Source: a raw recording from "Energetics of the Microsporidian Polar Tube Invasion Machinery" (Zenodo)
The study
The authors examine the energetics of the polar tube, the invasion apparatus of microsporidia. Live Anncaliia algerae spores are filmed in a polar tube firing (germination) assay in media with 0, 0.5, 1, 2, 3 or 4% methylcellulose, a thickener that raises the viscosity of the medium; 0% is the control.

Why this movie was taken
It is one of many single-spore clips collected to compare firing across viscosities; this is Spore 3 of the 2% condition. It is a single panel with one greyscale transmitted-light channel (exact contrast method uncertain) and no fluorescent marker: brightness reflects refraction and focus. The field is 27.0 by 56.1 µm at 0.1524 µm per pixel. There are 267 frames, 7.59 ms apart (about 132 per second), covering 2.02 s; even spacing is assumed because some file timestamps are irregular. Time 0 is only the clip start; the germination trigger, its timing and the temperature are unknown. The authors cropped the clip in space and time around one spore, and other spores and their tubes may be in view. All frames are kept, with light smoothing and a contrast curve that boosts faint detail.

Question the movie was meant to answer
In medium with 2% methylcellulose, does the spore fire its polar tube during the clip, and if so, when, how fast and how far does the tube extend?

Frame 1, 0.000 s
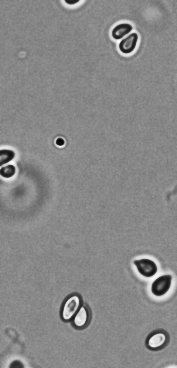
These are spores of *Anncaliia algerae*, a microsporidian parasite that infects by firing a hollow tube through which its infectious contents travel into a host cell. In a dormant spore, a rigid wall of protein and chitin encloses the sporoplasm, the polar tube coiled around it and anchored at the apical end, and a posterior vacuole. In the usual model, germination raises internal pressure, probably through water influx. The wall yields at the apex, the tube everts like a turned-out sleeve, and the expanding vacuole helps push the sporoplasm, including the nuclei, through it. Other work finds that firing takes at most a few seconds. Methylcellulose at 2% raises the drag on the moving tube, so its speed and length test how the spore spends its energy.

No fresh tube projects from any in-focus spore, so firing has not visibly begun. Three spores near one end of the field, two of them touching, have bright interiors, consistent with dense, intact contents; the grey core in one may be the vacuole. Others are dark with bright rims. They may have already discharged or lost contents, but focus could also contribute. Two of the dark spores taper to a point, and so does one bright member of the touching pair, so a tapered end need not mark a spent spore. Faint strands nearby may be old tubes.

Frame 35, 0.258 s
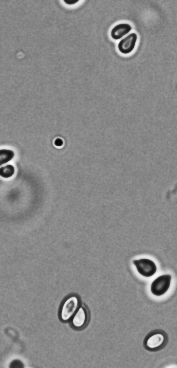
No spore has fired in this first quarter second. The three bright spores keep their outlines and bright interiors, and the grey core of one touching spore neither swells nor shifts within it, so there is no visible sign of a wall yielding, a tube everting or contents leaving. Pressure could still be building, because a stiff wall can hold rising pressure with little change in shape, but this contrast cannot distinguish that from dormancy.

The dark, pointed spores also stay the same, with nothing advancing from their tips, which fits spores that are already spent without proving it.

The small movement that does occur is passive: the bright spores creep about 0.3 µm the same way, the pointed pair less, the blurred out-of-focus body more, and the faint strands hardly at all. Unequal drift suggests a slow flow of the thickened medium past objects at different heights, with the strands probably stuck to the glass.

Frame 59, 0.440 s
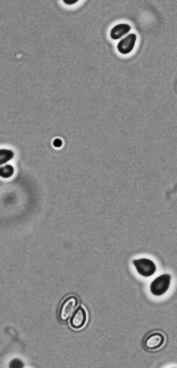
Still no spore fires. The three bright spores do look different: from about 0.38 s their interiors dim and their dark surrounds break into thin dark and bright rings. Discharge would be expected to begin in a single spore, with a tube emerging from its apex. Instead, all three change together, including the one lying apart, while the dark spores deepen and the out-of-focus body and a tiny particle also change their patterns. That shared timing points to a small focus shift rather than water entry or loss of sporoplasm. The spore walls keep their shape, the grey core remains in place, and no tube appears from either the bright or the pointed spores.

This weakens the first note's link between brightness and contents: bright and dark spores may simply sit at different heights, so the dark ones could still be loaded. Any pressure rise inside a stiff wall remains invisible here.

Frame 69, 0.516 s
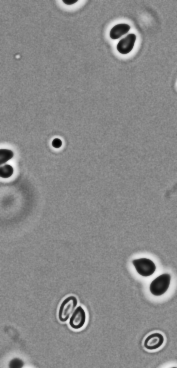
The spores are still holding their charge or are already spent: no wall opens and no tube emerges in this interval. The three formerly bright spores keep their size and outline while their dark rims thicken and their interiors dim smoothly, all at the same pace. The pointed dark spores also lose most of their paler centres. A spore emptying through its tube would change alone and abruptly, so a continuing focus shift remains the better explanation.

As it proceeds, the bright spores come to resemble the dark ones, with a dark rim inside a bright halo, and the tapered member of the touching pair, pointed from the start, now looks much like the pointed dark spores. This further undercuts the first note's suggestion that the dark spores may be spent. A grey core now appears in the lone spore too, so the earlier vacuole reading is doubtful: it may be a refraction pattern shared by intact spores. Whether pressure is rising inside any spore cannot be told from this contrast.

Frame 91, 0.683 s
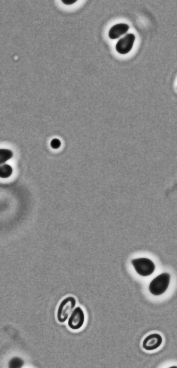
No spore discharges in this interval, so any that are loaded are still holding their tubes. The walls keep their size and outline, and nothing advances from the pointed spores or from the tapered end of the touching pair. In other work, tube extension is rapid once it begins, so a new tube in focus should be obvious within a few frames.

The touching pair and the lone spore continue to change gradually and together, with thicker dark rims and smaller pale centres, which supports focus drift over loss of contents. In the more slender touching spore, the rim now looks interrupted beside its neighbour. The gap develops gradually where the neighbour's halo overlaps it, and nothing emerges, so it is probably optical rather than a breach in the wall.

The slow flow also persists: most spores move about 0.1–0.3 µm the same way, the blurred body moves farther, and the strand at the field's edge hardly shifts. This is passive transport, not recoil from firing.

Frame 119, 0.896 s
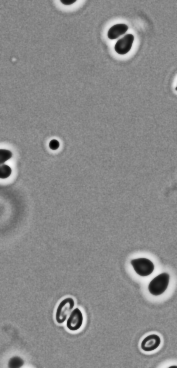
No spore fires in this interval either, so nearly 0.9 s into the clip no tube has been launched into the thickened medium. Nothing advances from the tapered ends of the pointed spores or the touching pair. Each wall keeps its outline, and no spore shrinks or jolts as might be expected if its contents left suddenly.

In the slender touching spore, the interrupted rim neither widens nor releases material, which strengthens the optical explanation over a wall breach. The pale centres of the touching pair and lone spore narrow only slightly as their rims thicken, so the shared focus drift is continuing slowly.

The touching pair, lone spore and small round body are carried about 0.2–0.3 µm the same way, the pointed pair less, and the blurred body farther, all without abrupt movement. That is still passive flow. The spores may be dormant, slowly building pressure or already spent; stable outlines cannot separate these states.

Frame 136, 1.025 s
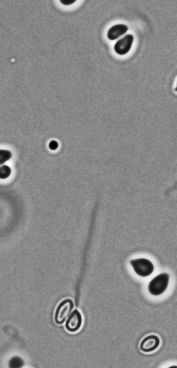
One spore has now fired: the tapered member of the touching pair, whose wall has yielded at its pointed end. The tube begins slowly, appearing as a stub from about 0.91 s, roughly 1.5 µm long by 0.92 s and reaching only about 2–2.5 µm by 0.957 s. It then extends to about 5 µm at 0.980 s, 11 µm at 1.002 s and 17–18 µm at 1.025 s. Its speed rises from roughly 30 to about 270 µm/s, although the blurred tip makes these projected lengths minimums.

Acceleration despite lengthening suggests that driving force initially outpaces drag; the slow start may reflect a narrow opening. The older section holds its course as the tip advances, consistent with eversion at the tip.

The spore keeps its outline. Its centre pales markedly as the tube lengthens, more than the lone spore's, which also brightens as focus drifts; tube and contents leaving the spore could contribute, but this contrast cannot prove it. The pair's small backward shift could be recoil, but drift contributes. No sporoplasm has visibly emerged. The firing shows that a tapered end can mark a loaded spore's apex.

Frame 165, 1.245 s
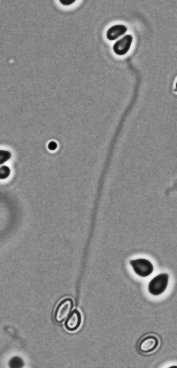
The tube keeps accelerating at first, then rapidly brakes as it completes its visible extension of about 40 µm. It lengthens from about 17–18 to 29 µm by 1.063 s and 34–35 µm by 1.078 s, peaking near 370 µm/s at about 1.055–1.07 s. It then slows to about 200 µm/s by 1.085 s and about 50 µm/s after 1.10 s, when it is 38 µm long, and turns sharply toward the distant spore pair. Peak speed with some 30 µm already out shows that drag on the growing length does not yet limit it. The abrupt braking fits a tube reserve that is nearly used up, although falling pressure or contact near the pair could also contribute. The tip enters that pair's halo by about 1.13–1.14 s, so neither its stopping time nor final length is certain.

The older shaft largely keeps its course while new tube appears ahead, again fitting eversion at the tip. Later the kink rounds into a curve, perhaps from continued push, relaxation or flow. The distant pair only drifts with its surroundings, giving no evidence of a hit or penetration.

The fired spore keeps its outline, as expected of a rigid wall, and no sporoplasm is visible; cargo passage cannot be judged.

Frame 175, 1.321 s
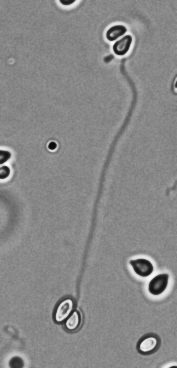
The fired tube has stopped its fast extension, and something is now emerging slowly beside the distant pair: possibly the tube's hidden end or the first sporoplasm leaving it. A dark tip appears at the edge of that pair's halo by 1.261 s and becomes a stub about 1.5 µm long by 1.321 s, its end advancing only about 15–20 µm/s, far below the tube's earlier speed. The tube enters the halo nearby and its last bend swings about 1 µm toward the stub, so the two may connect behind the halo. In other work sporoplasm emerges after extension, usually as a rounded droplet, so this rod is not clear proof of cargo. The neighbouring spore could instead be starting to fire, as the first spore also began slowly, but the stub lies by its blunt end rather than its tapered one.

The fired spore and the unfired ones brighten inside together as focus shifts, so this says nothing certain about emptying.

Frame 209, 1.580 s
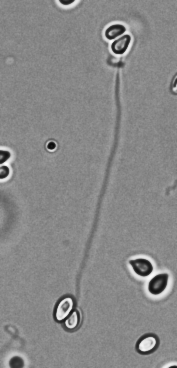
The fired tube is no longer lengthening visibly; it is straightening, and this exposes its far end. The bend nearest the distant pair swings sideways by about 2.5 µm, faster before about 1.40 s and then more slowly, as expected if a flexible tube relaxes against viscous drag. As the shaft pulls clear of that pair's halo, the stub proves to join it by 1.405 s and settles into a small hook. This makes the hidden tube end the best reading of the stub and weakens the idea that the neighbouring spore was starting to fire.

The shaft's traced path shortens by roughly 2 µm while the exposed hook adds a similar length, so total length stays near 38–40 µm. In other work tubes can shorten after full extension, but simple relaxation could explain this too.

A dark knob grows slightly where hook and shaft meet. It may be overlapping tube or a little cargo, but no rounded sporoplasm droplet is visible.

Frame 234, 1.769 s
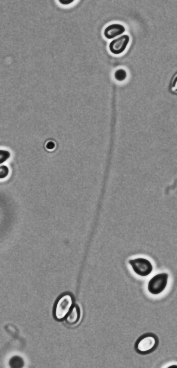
The fired spore is now delivering its cargo: a dense body, almost certainly the sporoplasm, leaves the far end of the tube and rounds into a droplet. Little changes until 1.715 s. At 1.723 s a dark body about 1 µm wide appears beside the shaft, about 1.5 µm from the knob on the side nearer the fired spore; by 1.739 s it measures about 1.1 by 1.5 µm, and by 1.769 s it is a sphere about 1.7 µm across, much wider than the tube. Squeezed cytoplasm probably swells and rounds up once free, pulled by tension in its membrane.

The tube loses about half its contrast in an ordered way: its spore end fades at about 1.747 s and its far end about 15–20 ms later, just as the droplet grows fastest. The other spores and the small round body keep their contrast. This suggests that the rear of the dense cargo sweeps outward at roughly 1 mm/s, although only two or three frames resolve it. In other work the tube wall stretches around cargo and contracts once it has left (PMC10931468).

The hook and knob persist beside the growing droplet and fade only as the tube empties, so the opening probably lies on a short unseen piece of tube beyond the knob.

The fired spore is already being pulled toward the droplet, by about 0.6 µm by 1.769 s, while the shaft straightens. Emergence comes about 0.6 s after fast extension ended. The droplet lies in the medium, with no host cell to receive it.

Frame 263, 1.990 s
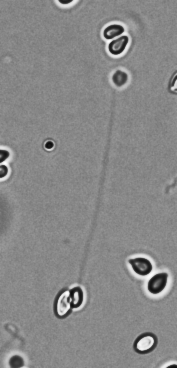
The fired spore continues to be hauled along its own tube, which is probably shortening as the last cargo leaves it. The spore slides about 2.4 µm further past its neighbour toward the droplet, at roughly 40 µm/s at first, then slowing almost to rest. The droplet shifts about 0.5 µm the other way, so flow alone cannot explain the approach. The shaft was already nearly straight, yet its visible span falls by about 3 µm, consistent with elastic recoil against viscous drag; tilting or a fading end could contribute. In other work, tubes of this species also shorten rapidly once sporoplasm is released (PMC10468886).

The spore's outline stays rigid. Its darker rim develops while its neighbour and the lone spore keep theirs, so it probably marks a new height rather than emptying. The neighbour shifts about 0.5–0.8 µm, perhaps dragged by contact.

The sporoplasm widens from about 1.7 to 2.0 µm within 30 ms, while the tube finishes fading, then more slowly to 2.2–2.3 µm, turning paler and slightly lobed. The fast part fits late cargo; water uptake could enlarge it later, and defocus may exaggerate both. The tube stays faint, which still fits loss of dense contents.

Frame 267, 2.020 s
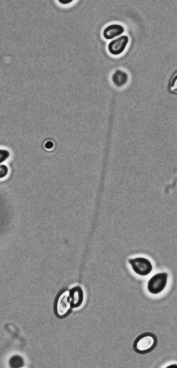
The fired spore, its tube and the sporoplasm have come nearly to rest: over these last 30 ms, neither the spore nor the droplet moves beyond frame-to-frame jitter. The pull that drew them together has therefore largely been spent, as expected if a stretched tube relaxes to a shorter length against viscous drag and then stalls. The droplet keeps its size of about 2.3 µm and its slightly lobed outline, so any swelling or late cargo entry has slowed or stopped on this timescale.

About 30–32 µm now separates the spore's edge from the droplet along a nearly straight shaft, against a peak traced length of 38–40 µm. This supports tube shortening, although tilt or a faded end could hide part of it.

In 2% methylcellulose this spore therefore fired from about 0.91 s, peaked near 370 µm/s at about 1.06 s and began releasing its sporoplasm at 1.72 s, about 0.8 s after firing began. No other spore visibly fired.

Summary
A microsporidian spore stores a coiled polar tube and sporoplasm inside a rigid wall. In the usual model, internal pressure opens the apex, everts the tube and drives the cargo through it. Nothing visibly fired until about 0.91 s; earlier changes in spore brightness were shared by several spores and reflect focus. The tapered member of the touching pair then put out a short stub, accelerated to about 270 µm/s by 1.02 s and 370 µm/s near 1.06 s, and braked sharply from about 1.08 s, reaching 38 µm at 1.10 s. The older shaft held its course while new tube appeared ahead, consistent with tip eversion. From about 1.26 to 1.58 s the tube straightened, exposing a hooked end. Sporoplasm appeared at 1.72 s and was a 1.7 µm sphere by 1.77 s. As it grew, the tube faded from the spore end outward within about 20 ms, as if the rear of the cargo were passing along it. Spore and droplet drew together, mostly after 1.75 s, before nearly stopping by 2.02 s. The spore's outline stayed rigid throughout, and no other spore visibly fired.

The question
Yes: in 2% methylcellulose this spore fired. The tube was first visible at about 0.91 s, grew slowly to 2–2.5 µm by 0.957 s, then peaked near 370 µm/s at about 1.06 s. Most extension took under 0.2 s, and the traced length reached about 38–40 µm. The frames from 0.91 to 1.14 s show this; 1.025 s catches mid-extension, and 1.580 s shows the extended tube and its end. The movie answers clearly whether and when, and partly how fast and how far, because the tip blurs and then enters another pair's halo, lengths are projected, and even frame spacing is assumed. One spore cannot show methylcellulose's effect, and the delay from the germination trigger is unknown.

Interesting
1. Cargo emerged about 0.6 s after fast extension ended, yet the tube then emptied from spore end to far end in about 20 ms, roughly 1 mm/s. Sporoplasm may therefore fill the tube and pause before a rapid final release, rather than simply travel slowly. The delay is fairly certain, and another spore filmed in 2% methylcellulose fades in the same order, but only a few frames resolve the sweep and its cause is unknown. Labelling nuclei and cytoplasm and imaging their passage faster, at several viscosities, would test this.

2. The spore was pulled about 3 µm toward the droplet, starting while cargo was still emerging and fastest as the tube emptied. The tube may store elastic strain and shorten as its contents leave, with the droplet acting as a drag anchor. The approach is clear, but shortening is only probable because tilt could contribute. Fast three-dimensional imaging of a labelled tube, with stretching tests on isolated tubes, would test this.

3. The droplet widened from 1.7 to 2.2–2.3 µm, a little over 2-fold in volume if spherical and in focus, quickly while the tube was still fading and then slowly. Late cargo, osmotic swelling or defocus could explain this, so confidence is low. A membrane dye, volumetric imaging and media of different osmolarity could separate them.

